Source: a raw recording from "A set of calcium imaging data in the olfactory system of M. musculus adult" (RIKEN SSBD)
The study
Two-photon GCaMP imaging in living adult mice of olfactory sensory neurons (OSNs) and mitral/tufted cell dendrites, under controlled nasal airflow and odor presentation. Across series, airflow rate, odor, dilution and periodic versus continuous airflow vary.

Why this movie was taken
It is one trial of many, from a series on mechanosensory (airflow) responses. It films OSN cell bodies in the olfactory epithelium; this site and an odor stimulus of unknown identity are inferred from the folder name "OE_odor". GCaMP variant and mouse genotype are not given. Artificial sniffing is inferred at one cycle per 0.6 s. Stimulus times are not recorded; odor onset near 49 s is inferred from sampled trials of the series. Both panels show the same 509 x 24 µm strip, 0.66 µm per pixel, enlarged 3x. Top: fluorescence (gray, fixed contrast). Bottom: blurred dF/F against the 42-47 s mean: black no change, red +18%, yellow +48%, white +90% or more (clipped), blue -15%, cyan -30%. 282 frames, 0.106 s apart, each the mean of 3 scans, cover 30.0-59.8 s of a 60 s recording. There is no motion or bleaching correction, and airflow may move the tissue.

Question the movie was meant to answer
Does calcium in individual OSN cell bodies change during artificial sniffing and around the presumed odor period, and if so, in which cells and when?

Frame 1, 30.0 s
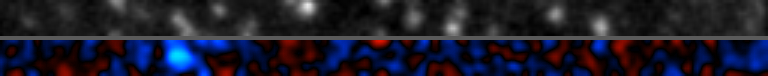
Olfactory sensory neuron cell bodies sit in the olfactory epithelium, each typically expressing one odorant receptor. From other work, receptor binding at the cilia raises cAMP through Golf and adenylyl cyclase III. CNG channels then admit Na+ and Ca2+, a calcium-activated chloride current adds depolarisation, and spiking opens voltage-gated calcium channels in the soma, where GCaMP reports the calcium. Airflow can drive some of these neurons through the same cascade, so artificial sniffing asks which cells follow pressure, and the presumed odor near 49 s asks which also follow chemistry. Because neighbours usually carry different receptors, I expect sparse, cell-by-cell responses.

At 30.0 s the strip holds about a dozen distinct bright somata among dimmer ones, differences that could reflect resting calcium, GCaMP expression or depth. Most of the epithelium sits near its 42–47 s reference, with small scattered rises and falls that look like noise. One soma stands out, roughly a quarter or more below its reference: its calcium is low now relative to that later window, when it was probably more active. Slow drift or tissue movement could also do this. A single frame cannot show whether any cell is following the sniff cycle.

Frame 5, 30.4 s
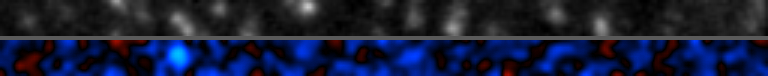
No neuron shows a convincing calcium response over this 0.4 s, which is less than one presumed sniff cycle. The one soma that was low at the start stays about a quarter or more below its 42–47 s level in every frame, so random noise is now an unlikely explanation. Either its calcium really is lower now than it will be later, or slow drift has changed how much of the cell is sampled.

By 30.3–30.4 s most of the strip dips slightly below reference, in somata and in the dim tissue between them alike. Neurons carrying different receptors would not be expected to lose calcium together this quickly, so a small shift of the epithelium in depth, perhaps with airflow, is more likely. One mid-strip soma brightens at 30.2 s and falls below reference by 30.4 s. That swing is probably noise plus the shared dip, since somatic GCaMP signals usually decay more slowly. Sniff locking would need to repeat over several cycles.

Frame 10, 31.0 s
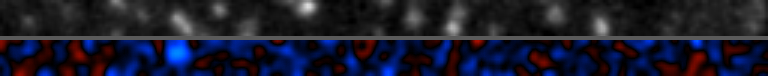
The OSNs still show no convincing calcium response, although this 0.6 s spans about one presumed sniff cycle. The widespread dip lifts by 30.6 s, and a milder one may return at 31.0 s. That spacing would suit tissue rocking with airflow, but one repeat is too little to establish a rhythm.

At 30.6 s a mid-strip patch rises for a single frame, covering somata and the dim tissue between them, and is gone by 30.7 s. A somatic calcium transient should stay within a cell and usually decays over several frames, so noise or brief movement is more likely.

The persistently low soma remains about a fifth to a quarter below its later reference, with no clear sniff-timed swing. Its deficit covers one end of an elongated bright profile, perhaps two overlapping cells, without a matching rise beside it. That makes a simple sideways shift less likely, but a depth change remains possible, as does lower resting calcium.

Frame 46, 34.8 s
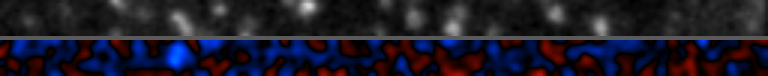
The epithelium now shows a sniff-paced rhythm, but no OSN soma raises its calcium. Over these six presumed cycles the whole strip brightens and dims by about 1% either way every 0.6 s, and several bright mid-strip somata swing by 4–6%. The dim tissue between cells moves in the same phase, as expected if airflow rocks the epithelium through the focal plane. Airflow-driven calcium in every cell could also look like this, but neurons carrying different receptors would probably not all peak together. No soma shows a sustained build-up on top of the rhythm.

The low soma partly recovers, from roughly 20–22% below its 42–47 s level at 31–32 s to about 16% below by 34.5 s, continuing the climb from about 30% below at 30.0 s. It does not share the strip's rhythm measurably. Most neighbours sit only a few percent below reference, so movement of the whole epithelium cannot explain its deficit. Lower firing than later would fit, though a local depth shift is still possible. A mid-strip soma dips at 32.9–33.5 s and is back near reference by 34.8 s, within its sniff-paced swing.

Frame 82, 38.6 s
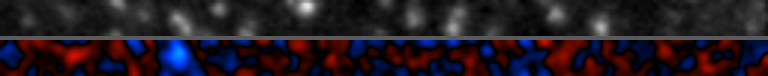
The OSNs remain quiet: no soma develops a sustained calcium rise over another 3.8 s, about six presumed sniffs. The sniff-paced rhythm continues at the same size, about 1% for the strip and 4–6% for several mid-strip somata, and still includes the dim tissue. It does not ratchet upward, so airflow leaves no lasting calcium load in the cell bodies, and tissue movement remains its likeliest source. One mid-strip soma and the tissue around it sit slightly above reference at 36.0–37.3 s, but the excess is no larger than flicker elsewhere and has gone by 38.0 s.

The low soma has stopped recovering. Having climbed from about 30% to 16% below its 42–47 s level, it now holds near 15–17% and slips slightly deeper toward 38.6 s. This stalled course fits neither a steady drift nor a single burst of calcium entry; a tonic change in firing or an irregular local depth shift are both possible. How it reaches the reference level should help decide: a fast rise with slower decay would favour calcium entry, whereas a lasting step or gradual climb could also be a depth shift.

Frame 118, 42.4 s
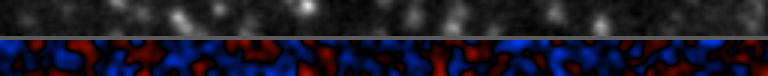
The persistently low OSN soma now climbs to its later level, while its neighbours show no lasting calcium rise. It stays about 18–20% below reference until roughly 40.3 s, then rises to within about 5% by 41.8 s, a ramp of about 1.5 s. Because this lead-up lies mostly outside the 42–47 s reference window, it is a real change in the cell's signal rather than a product of the reference.

The ramp lacks the sharp upstroke and decay of a burst of calcium entry. A switch to higher spontaneous or airflow-driven firing could raise resting calcium this way, as could a local depth shift. The other end of the same elongated profile rises by only a few percent, so any shift would have to be very local. A shared brightening is not the cause, since the strip averaged over sniff cycles stays within about 1% of its level. The sniff-paced rhythm continues unchanged in somata and dim tissue alike, so airflow-driven calcium remains undemonstrated before the presumed odor.

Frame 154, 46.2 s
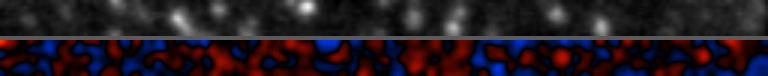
The OSNs stay at rest through the last seconds before the presumed odor. No soma builds a lasting calcium rise, so airflow is still not driving a sustained somatic response above the noise. These seconds lie inside the 42–47 s reference, so average change is near zero by construction. The formerly low soma settles at its new level from about 43 s without further burst or decay. That makes its earlier climb a lasting step, which suits a change in tonic firing or a local depth shift better than a discrete transient.

The strip still brightens and dims by about 1% with each 0.6 s cycle, in somata and dim tissue alike, with no slow rise once cycles are averaged. Tissue rocking with airflow remains likelier than simultaneous activation of neurons with different receptors. At 46.2 s a compact rise of under 20% overlaps one soma that swings about 6% with every sniff, and it comes at a crest of that rhythm. Without a lead-up it is not a candidate transient.

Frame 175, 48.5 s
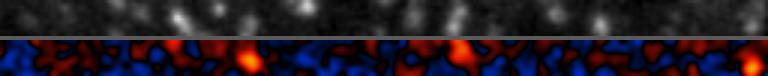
Three separate OSN somata raise their calcium almost together, the first convincing response in this strip. All are near reference at 48.1 s and depart from it between 48.2 and 48.4 s. By 48.5 s, within one presumed sniff, a dim soma and one at the far end of the strip are roughly 40% up, and the upper cell of a close pair is about 30% up. Each rise fits a cell that also brightens in the raw fluorescence, while most somata between them stay flat. The sniff-paced movement of the epithelium is far smaller than this and would not pick out three cells, one of which hardly takes part in it.

Sparse, simultaneous onset suits a shared stimulus reaching neurons with suitable receptors, followed by CNG-channel opening, spiking and somatic calcium entry. Odor is the likely trigger. The start slightly before 49 s is compatible with that inferred onset, but altered airflow is not excluded, although the sniff rhythm itself shows no change in timing or size beforehand.

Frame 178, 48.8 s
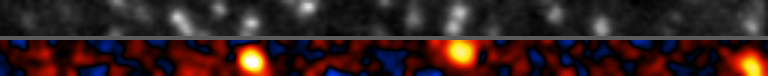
The same three OSN somata keep accumulating calcium, so calcium entry is still outpacing clearance in each of them. The initially dim soma climbs fastest, from about 40% up to at least 90%, where the scale clips. The upper cell of the close pair goes from about 30% to 70%, and the far-end soma reaches about 65% by 48.7 s and then pauses.

Growth over successive frames within fixed cell outlines rules out flicker and makes local movement unlikely, especially as the lower cell of the pair stays near reference. Sustained CNG-channel current and repeated spiking, adding somatic calcium faster than pumps remove it, would probably give this ramp, smoothed by GCaMP's own kinetics. Different slopes could reflect receptor affinity, excitability or baseline fluorescence. No fourth soma has clearly joined; the faint, widespread rise elsewhere coincides with a crest of the sniff-paced rhythm. Odor remains the likelier trigger, with altered airflow still possible.

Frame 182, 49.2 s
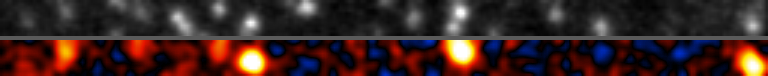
A second group of OSN somata joins the response while the first three stay strongly active. All three recruits lie toward the end of the strip opposite the far-end responder and leave reference together at about 48.9 s. A fourth, dim soma near that end reaches about 45% by 49.1–49.2 s. Two others, including one beside the initially dim responder, reach about 20–30% and are not yet as secure. Their rise continues through 49.0–49.1 s, when a sniff-paced trough dims much of the strip, and the bright elongated profile between them stays nearly flat, so shared movement is not the cause.

The upper cell of the close pair climbs from about 70% to the clipping level, and the far-end soma reaches about 80–90%. Calcium entry still exceeds clearance in both; clipping hides the initially dim soma's course.

The recruits lag the strong cells by roughly half a second, close to one presumed sniff. Weaker receptor affinity, with odor building up over a second sniff, could explain this, as could slower spike recruitment or later odor arrival.

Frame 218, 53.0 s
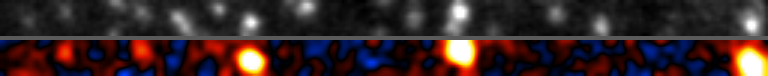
The responding OSNs reach their peaks and then separate by kinetics. The three strong cells stay clipped in dF/F, but their raw fluorescence keeps growing until about 51–52 s, so calcium entry outpaces clearance for some 3 s after onset. By 53.0 s the initially dim cell has lost about a tenth of its peak response, while the upper cell of the pair and the far-end soma have barely declined.

The weaker cells turn over sooner or fall faster. The fourth soma holds near 40–45% until about 51 s, then falls to about 25% by 53.0 s. The two tentative somata peak near 30–35% at about 51 s, which makes them real responders; the one beside the initially dim cell then falls below 20% and the other to about 20–25%. A fifth, very dim soma at the same end rises more slowly, to about 15–20% near 51 s, a probable weak response.

Odor may be waning, with better-matched receptors still driven; adaptation through calcium–calmodulin inhibition of CNG channels, or slower clearance from higher calcium loads, could also contribute. The sniff rhythm persists at its earlier phase. The initially dim cell's share of it stays near 5–6% of that cell's own brightness, as movement predicts, so no added sniff-locked calcium is shown.

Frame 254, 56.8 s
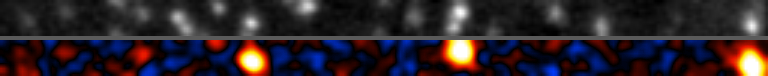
The responding OSNs are all declining now, with calcium clearance ahead of entry, yet the three strong cells remain far above rest eight seconds after onset. The initially dim responder falls steadily, from about nine-tenths to six-tenths of its peak response, with no levelling off. The far-end soma and the upper cell of the pair fall more gradually, to a little over seven-tenths. The clipped core of all three shrinks, though it still reaches at least 90%.

The fourth soma sinks from about 25% to 10–15%. One lingering weak responder declines from about 20% to near 13%, and the one beside the initially dim cell no longer stands out reliably. The soma that was low before 42 s slips again, to about 8–10% below reference by 56–57 s. Odor suppression of its basal firing could do this, but its earlier unexplained swing was larger, so renewed local drift is as likely.

Somatic GCaMP signals usually decay within a second or two once spiking stops, so persistence this long probably needs continued drive, perhaps odor lingering in the mucus, or unusually slow calcium extrusion. Adaptation during continuing odor could equally give the slow decline. Most other somata stay near reference, so a shared depth shift is unlikely to explain this fading.

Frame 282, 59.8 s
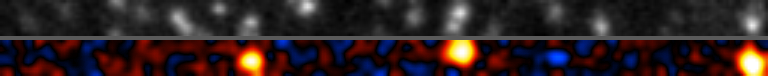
The three strong OSNs are still clearing calcium slowly at the end of the recording, about 11 s after onset, and none has returned to rest. The initially dim responder is furthest along, near half of its peak response, and its centre now lies near or just below the clipping level. The upper cell of the pair and the far-end soma also continue down, to about 60–65% of their peaks, and remain clipped at their centres. The weaker responders no longer stand out in single frames, although averaged over several sniffs the fourth soma and one weak responder still sit some 5–8% above reference. The soma that slipped to about 10% below reference near 57 s is back within about 3%. The dip at 57.4 s is one trough of the sniff-paced rhythm, shared by dim tissue and somata.

Such a slow tail would fit lingering odor in the mucus, partial adaptation or slow calcium extrusion; this trial cannot separate them. It supports a sparse response near the presumed odor onset: three strong somata, then three weaker ones about one sniff later, and probably a very dim further cell. The sniff rhythm is real, but its shared phase with the dim tissue points to movement, so sniff-locked somatic calcium remains undemonstrated. Without stimulus records an airflow change is not excluded.

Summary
Each OSN typically expresses one odorant receptor. From other work, odor or airflow raises cAMP, opening CNG channels (PMC7198493); chloride current and spiking follow, and voltage-gated channels admit calcium to the soma, where GCaMP reports it. Throughout the recording the whole strip brightens and dims by about 1% either way every 0.6 s, and by 4–6% in several somata. Dim tissue shares this rhythm's phase, so it is probably mostly airflow-driven movement. From 30 to 48 s no soma built a lasting response on top of it. One soma began about 30% below its 42–47 s level, recovered to about 16% below, stalled, then stepped up over 40.3–41.8 s, through tonic calcium or local drift. At about 48.3 s three separated somata brightened together, all reaching about 80% or more by 49.2 s and peaking near 51–52 s. Three weaker somata joined about half a second after them and peaked near 30–45%; a very dim seventh cell probably followed. The weak responses faded almost to the flicker, while the strong cells declined steadily but kept roughly 45–65% of their peak at the end. Sparse recruitment fits different receptors meeting one shared stimulus, probably odor.

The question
The movie answers partly. Around the presumed odor period, calcium clearly rises in three OSN somata: an initially dim cell, the upper cell of a close pair, and the far-end cell. Onset is at about 48.3 s, and the rise persists to 59.8 s. Three weaker cells, all toward the end of the strip opposite the far-end responder, rise from about 48.9 s; most other somata show no convincing rise. During presumed sniffing before 48 s, fluorescence does change with each cycle, but in many cells and the dim tissue together. After onset the initially dim cell's ripple keeps the same 5–6% share of its own brightness, as movement predicts. Sniff-locked calcium in individual somata is therefore not demonstrated, though small signals could hide under the movement. Without stimulus records, odor cannot be separated from altered airflow, although the rhythm keeps its timing and size across the onset.

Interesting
1. Strong responses outlast onset by 11 s, whereas weak ones fade sooner. Odor retained in mucus, continued firing or slow calcium extrusion could explain this. The persistence is certain, its cause is not. Measuring odor at the naris and varying pulse length and concentration, with a longer recording, would help.

2. Three weaker somata start together about half a second after the strong three, close to one sniff. Lower receptor affinity could delay threshold until a second sniff; later odor arrival at that end is less likely, since the initially dim strong cell lies next to one of them. I am fairly confident of the lag, but this is one trial. Repeats across dilutions should shorten the delay at higher concentration, and changing the sniff rate would test the sniff explanation.

3. The soma that was low before 42 s slips again after the odor response, to about 10% below reference near 57 s, then recovers to within 3%. Odor suppression of basal activity is possible, and inhibitory responses were harder to detect in OSN somata than in glomeruli in earlier imaging (PMC7335155). Its larger swing before the odor makes local drift at least as likely, so confidence is low. Repeated trials with blank air, volumetric imaging and a calcium-insensitive marker would distinguish them.

